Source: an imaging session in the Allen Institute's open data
# Quieted by coarse stripes, roused by flashes and running: deep layer 2/3 of one mouse's visual cortex

A high-contrast grating drifting across the whole screen is the classic way to excite visual cortex. In this mouse, while it sat still, a coarse one lowered the activity of the excitatory cells as a group. It pushed them below their level on a blank screen, and they rebounded when the stripes vanished. A small patch of the same grating excited the population, even though it missed most of the cells' receptive fields. When the mouse ran, the full-screen grating stopped being suppressive. Yet running did almost nothing on a blank screen, and it had its largest effect when pictures were being flashed.

In this piece of cortex, then, neither a stimulus nor a behavioural state had a fixed effect. Each depended on the other.

## The circuit and the experiment

The cells lie in primary visual cortex, 242 to 322 micrometres below the surface. That is the lower part of layer 2/3, perhaps touching layer 4. Excitatory cells here receive input from layer 4 and the thalamus, excite one another, and project to higher visual areas. Each has a receptive field, the small region of the scene that drives it directly. Local inhibitory cells, which were not visible in this experiment, let the rest of the scene and the animal's state alter that drive.

The mouse was a six-month-old female whose excitatory neurons made the calcium indicator GCaMP6s. Six planes were imaged about six times a second for an hour, as part of the Allen Institute's V1 Deep Dive. Many cells showed up in more than one plane, and 2,402 outlines reduced to about 1,500 distinct cells. Activity is given as a percentage change in fluorescence, after removing the estimated glow of the surrounding axons and dendrites, the neuropil. Averages over all cells are small because few cells fire at any moment.

The head-fixed mouse had no task. It saw drifting gratings, either full screen or in a patch 30 degrees wide, for two seconds each with one-second pauses. It also saw scattered black and white spots and natural photographs, both changing about three times a second, a repeated film, and five minutes of plain grey. It ran for 17% of the time, and its pupil was then 27% wider, so running here includes the arousal that comes with it.

The standard properties were present. Of all cells, 35% were tuned to the direction or stripe width of full-screen gratings, 21% distinguished among photographs, and 22% followed the film reliably. The spots revealed a clear receptive field in 16% (29% counting faint ones), nearly always for light or for dark alone. Responses began within about a tenth of a second of the stimulus.

## 1. At rest, a coarse full-screen grating suppresses the population

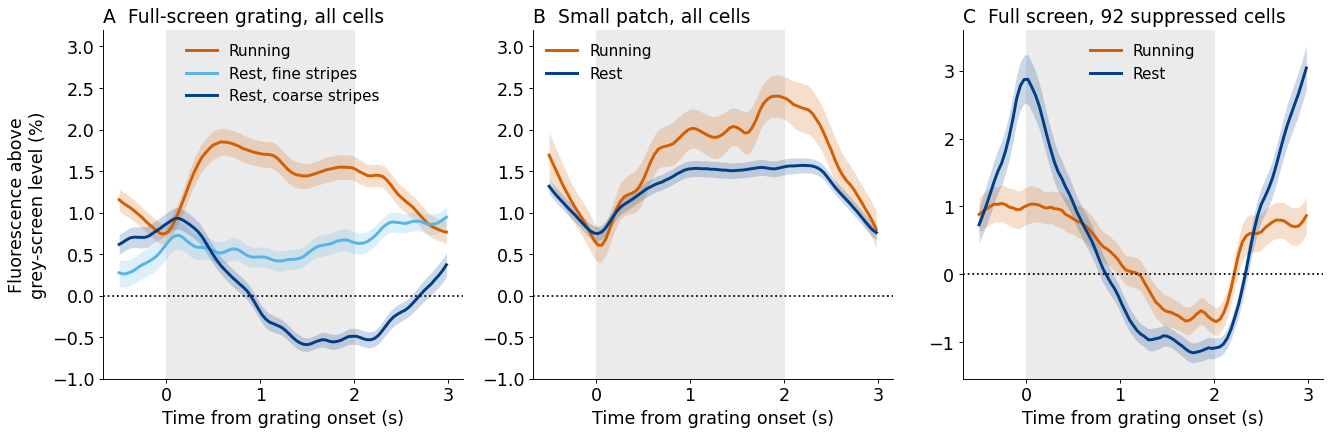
*Activity around a two-second grating (grey band). Zero is the resting level on the prolonged grey screen, and coloured bands are standard errors. The cells in C were chosen on other trials than those shown.*

Coarse full-screen stripes (0.04 cycles per degree) lowered mean fluorescence on 60 of 68 resting trials. The average fall was 1.2%, ending 0.5% below the grey-screen level. It appeared in all six planes and in two blocks 45 minutes apart. Stripes half as wide left the mean nearly unchanged. The small patch raised it by 0.6%.

The average hides a sharp division. Allowing for the indicator's slowness, tuned cells still rose by about 20% for their favourite grating, and gave nothing for the grating at right angles to it. Meanwhile 13% of all cells were reliably less active during gratings than in the pauses, against 6% that showed the reverse.

The suppressed cells did more than fall silent. Of 92 picked out on half the trials, 90 behaved the same way on the other half. They sank about 1% below their grey-screen level during the grating, then climbed 3% above it within a second of its end. Much of the apparent suppression is therefore the cutting short of a rebound from the previous grating. On the eight trials when a full-screen grating was omitted, population activity stayed high for seconds. It did not when a patch was omitted.

Neuropil contributes to this result. Subtracting it in full, probably an overcorrection, halved the population effect without removing it, and narrowed the cell counts to 9% against 7%.

The likely mechanism is surround suppression. In other work, somatostatin-expressing inhibitory cells pool excitation over a wide stretch of layer 2/3 and suppress their neighbours when a stimulus is large (Adesnik and colleagues, 2012, Nature). A uniform grating would recruit that inhibition broadly while strongly exciting only the few cells that match it. The rebound could be release from this inhibition, or a response to an afterimage. The recording cannot tell which.

## 2. Running lifts the net suppression

During running, full-screen gratings raised mean fluorescence by 0.7%, and even the coarse stripes no longer lowered it. Allowing for the indicator's slow decay, the population was more active during the grating than in the following pause on 85% of 53 running trials. At rest this was true on 31% of 131 trials. Tuned cells' responses to their favourite grating grew from 20% to 32%, while the response at right angles stayed below 2%. They became stronger and remained selective.

The change occurred in both blocks and on trials without rapid eye movements. Pupil size among resting trials did not predict the suppression, so modest changes in arousal were not enough to lift it. With neuropil subtracted in full, running still abolished the net suppression, but the net excitation all but vanished.

The suppressed cells still dipped during running (panel C), but their swing between grating and pause shrank to about 40%, mainly through a smaller rebound. Their low level need not mean that the grating inhibited them as strongly as before, because running alone lowered them by 0.8% on grey. In other work, running weakens surround suppression (Ayaz and colleagues, 2013, Current Biology) yet increases somatostatin cells' responses to large stimuli (Dipoppa and colleagues, 2018, Neuron). It may therefore withdraw inhibition or add excitation on top of it, and this session fits either.

## 3. A patch beside the receptive fields gives sharp tuning nearby and weak, broad excitation farther off

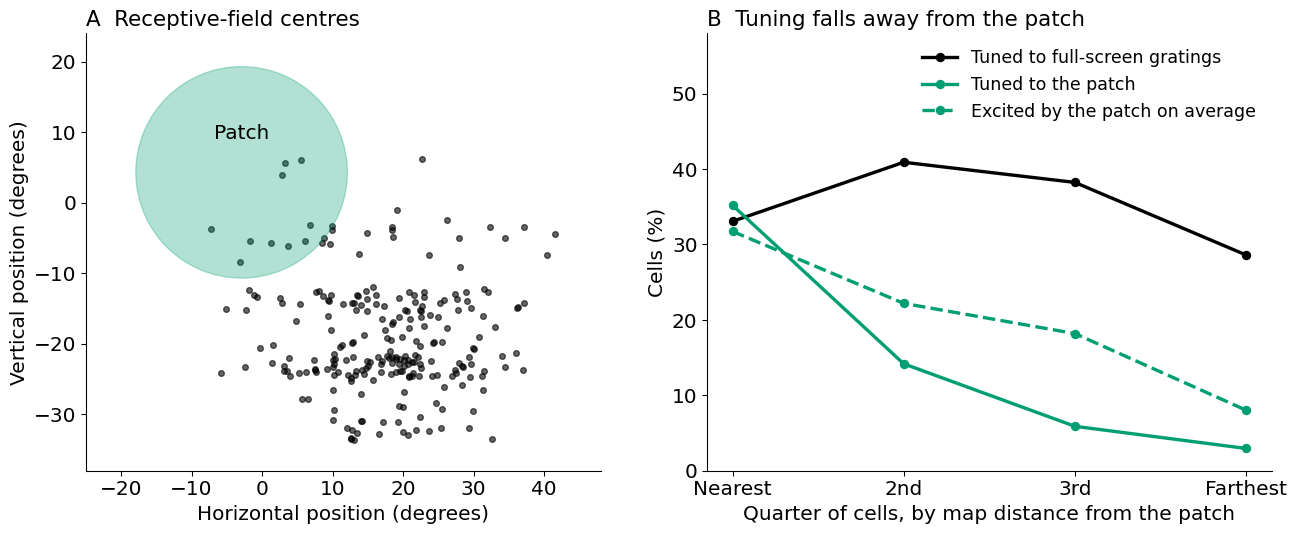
*A: centres of the 239 mapped receptive fields, slightly scattered for visibility, and the most likely position of the patch. B: cells grouped by where they sit in the cortical map of visual space.*

The patch, 15 degrees in radius, was off target. Assuming the standard spot size, the typical mapped receptive field lay about 33 degrees from its centre, or 23 degrees on the most generous reading of the screen coordinates. Because receptive fields shifted in an orderly way across the tissue, one corner of the imaged region looked at the patch and the rest looked progressively farther away.

The cells confirmed this geometry. From the nearest quarter of cells to the farthest, the share tuned to the patch fell from 35% to 14%, 6% and 3%. Tuning to full-screen gratings stayed between 29% and 41%, so the distant cells were perfectly able to respond. In the nearest quarter, cells tuned to either stimulus responded only about a fifth less to their best full-screen grating than to their best patch. This may understate surround suppression, since the patch only partly covered their fields.

Excitation spread farther than tuning. In the more distant half of the population, 13% of cells were excited by the patch and only 1% suppressed. Just 13% of those excited cells were tuned, compared with 58% in the nearest quarter. The difference remained among cells with responses of similar size. About a fifth of the distant excited cells were reliably suppressed by full-screen gratings, much like their neighbours.

Horizontal connections or feedback from higher areas, pooling over many orientations, could supply this broad drive. That is a guess, and the distant response is fragile. With full neuropil subtraction, 8% of distant cells were still excited, but the mean response of the farthest quarter vanished. Some of the signal may belong to passing axons and dendrites, and some to the fringes of receptive fields.

## 4. Running matters most when the scene is flashing

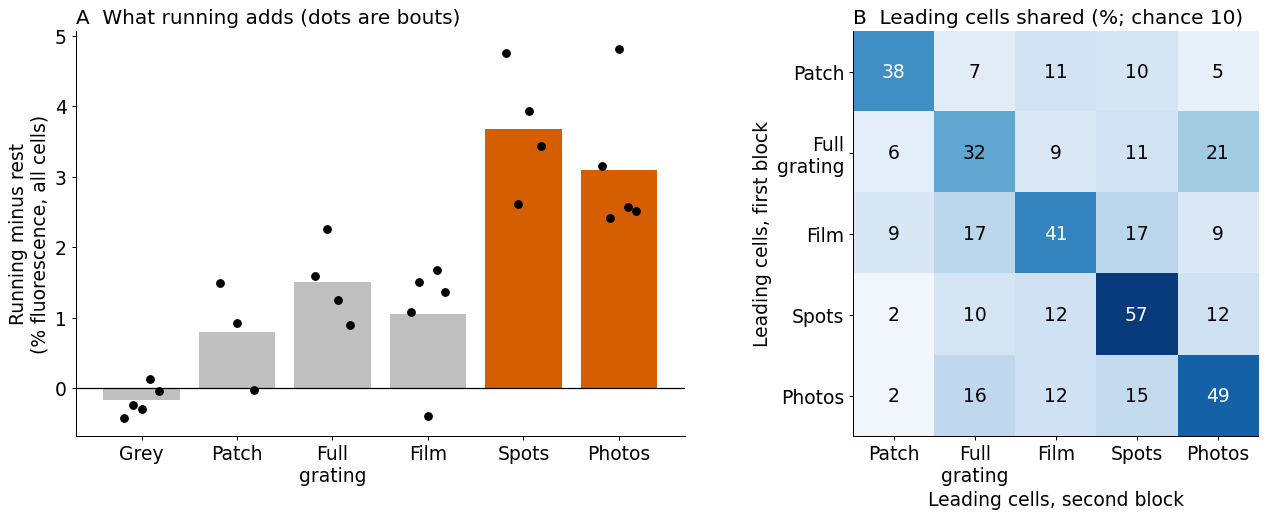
*A: the change in mean activity during each running bout, relative to nearby rest. B: overlap between the tenth of cells most engaged, relative to their own variability, in one block and in another.*

On the grey screen, running changed mean fluorescence by −0.2%. During gratings and the film it added 0.8 to 1.5%. During flashed photographs it added 3.1%, and during flashed spots 3.7%. All nine sustained running bouts during flashes had a larger effect than any of the 17 others. In terms of firing inferred from the calcium signal, running multiplied activity by 0.95 on grey, by about 1.3 to 1.4 during gratings and film, and by 1.8 during flashes.

Single cells showed the same shift. During flashes about a third of cells were significantly more active with running, and only 1 to 2% less active. On grey, 6% were more active and 13% less.

Speed does not explain this. The mouse ran at about 15 centimetres per second both on grey and during flashes, and faster during gratings and film. The difference survived matching pupil size and removing the moments around rapid eye movements. Full neuropil subtraction roughly halved both the effect during flashes and the share of cells excited, but left the effect the largest. Brain movement is an unlikely cause, since it should not depend on what the screen shows.

Running did not simply scale up whichever cells were already busy. During photographs, the tenth of cells most engaged at rest in one block gained 0.8% in the other, whereas the least engaged half gained 3.2%. During spots both groups gained about 3.4%. In both cases running drew in cells that had been contributing little.

Excitatory cells are known to respond little to running in darkness, although they do so during visual stimulation (Pakan and colleagues, 2016, eLife). This session adds a two- to fourfold difference between kinds of stimulus. One possibility is that each abrupt change of picture sends a volley that brings many cells close to firing before inhibition catches up. A small push from running would then carry many of them over threshold.

## 5. Each kind of stimulus has its own leading cells

Each of the five kinds of stimulus came in two blocks, 15 to 45 minutes apart. Of the 150 cells most engaged in the first block while the mouse rested, 32 to 57% were again among the top 150 in the second block of the same kind. Between different kinds the overlap averaged 11%, where chance is 10%. That ranking judges each cell against its own variability. By absolute response, the overlap was 41 to 66% within kinds and 18% between them, so some cells were broadly active. The groups returned after other stimuli had intervened, so slow drift cannot account for them.

Even spots and photographs, flashed at the same rhythm, shared only 12 to 15% of their leading cells. The preference also extended beyond particular pictures. Cells chosen during a loop of 12 photographs were later about as active for 106 other photographs (8% above grey) as for the original 12 (9%).

The groups overlapped too much to be exclusive cell classes. They were also intermingled, although the patch's leaders were three times as common in the nearest quarter as in the farthest. The clearest link was between photographs and full-screen gratings, at 16 to 21%. Differences among cells in field position, preferred size, timing and tolerance of a stimulated surround could produce this pattern.

## 6. The cells see in the eye's coordinates, and some register where it moves

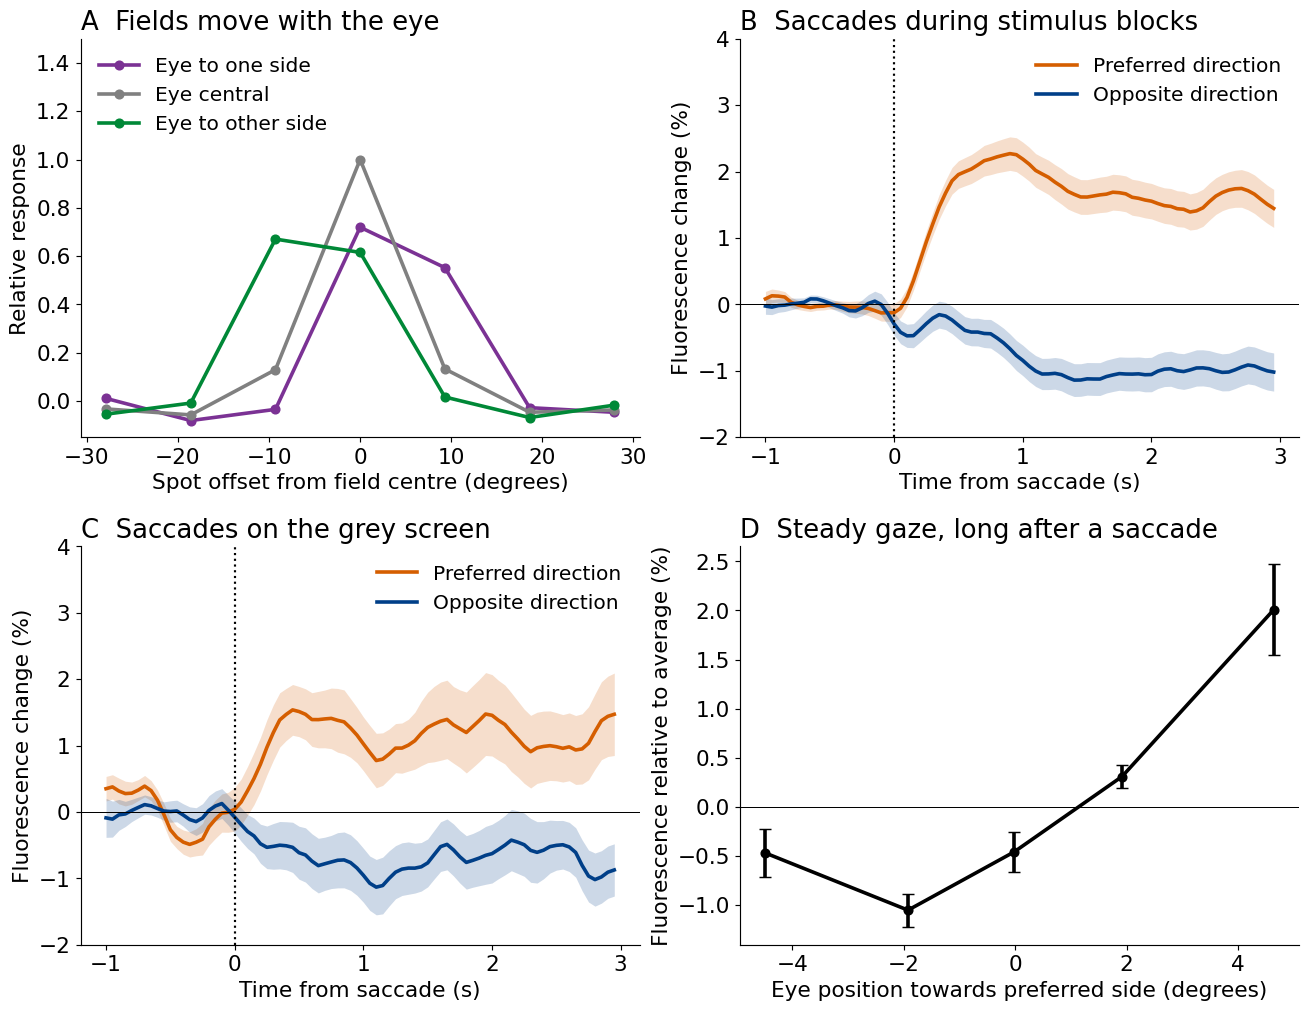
*A: the average receptive field at three horizontal eye positions. B and C: the 30 cells most selective for saccade direction, chosen on other saccades, with tissue movement removed. D: such cells during stimulus blocks, at least five seconds after a saccade.*

The mouse made 396 detectable saccades, rapid jumps of the eye. They came about 18 times a minute during running and five times a minute otherwise. Receptive fields moved with the eye, shifting 9 degrees across the screen between the outer thirds of eye positions. That is about the width of one mapping spot, so a fixed stimulus was far from fixed on the retina.

Saccades made at rest excited 11% of cells and suppressed fewer than 1%, although full neuropil subtraction left 3% of each. Either way, 6 to 7% of cells distinguished the two horizontal directions, against 1 to 2% at unrelated times. The population revealed the direction of 76% of held-out saccades, and the same pattern identified 36 of 50 saccades on the grey screen. A cell's preferred saccade direction was essentially unrelated to its preferred direction of grating motion (correlation 0.05).

Saccades also jolted the tissue sideways, by roughly a tenth of a cell's width or less, in opposite senses for the two directions. Head-fixed mice are known to attempt a head turn with their saccades (Meyer and colleagues, 2020, Current Biology). The jolt ended within half a second, and the direction signal survived its removal.

That signal lasted for seconds, and much of it reflected where the eye had landed. Long after a saccade, 26 of the 30 most selective cells were still more active when the eye rested towards their preferred side (panel D).

Electrical recordings show that the pulvinar, a thalamic nucleus, sends visual cortex a non-visual signal for saccade direction, independent of visual direction preference (Miura and Scanziani, 2022, Nature). It could contribute here. So could an eye-position signal or the shifted view itself, since the screen's edges remained visible even on grey.

## 7. The grey-screen circuit is quiet, and flashes set it swinging

With nothing to see, the cells were quiet and only weakly coupled. At rest, stimulus blocks raised inferred firing to 1.2 to 1.6 times the grey-screen rate. On grey, the second-by-second correlation between two well-separated cells averaged only 0.015, or between zero and 0.03 depending on how much neuropil was removed.

A faint trace of visual preference remained. Pairs that responded at similar moments of the film had a grey-screen correlation of 0.036, compared with 0.010 for dissimilar pairs. Across pairs the relationship was weak (correlation 0.07) but well beyond shuffled data, and it was weaker still for grating preferences (0.02). Cells with similar responses are known to connect preferentially (Ding and colleagues, 2024, bioRxiv), which could leave just such a trace.

The largest shared fluctuations at rest came during stimulation. Under flashed spots and photographs, the whole population swelled and subsided irregularly over seconds, with twice the amplitude seen on grey (1.4 times during the 12-photograph loop). Opposite sides of the imaged region rose and fell together, and the neuropil carried the swings strongly. The pictures did little to set their timing. When an identical sequence of photographs was replayed, the swings correlated at only 0.05 to 0.13 between repeats, compared with 0.40 for the film. They persisted away from saccades and followed the pupil only weakly.

A plausible guess is that the swings and the large running effect have one cause. Repeated flashes may hold the circuit where small internal changes in excitability move many cells at once.

## What one session can say

These results come from one hour in one small volume of one mouse, with only three to five running bouts for each kind of stimulus. Inhibitory cells and incoming pathways were not recorded, so every mechanism above is borrowed from other work or proposed. The direct observation is that the same excitatory cells could be suppressed, left unmoved or widely recruited, depending on what the screen showed and whether the mouse was running.

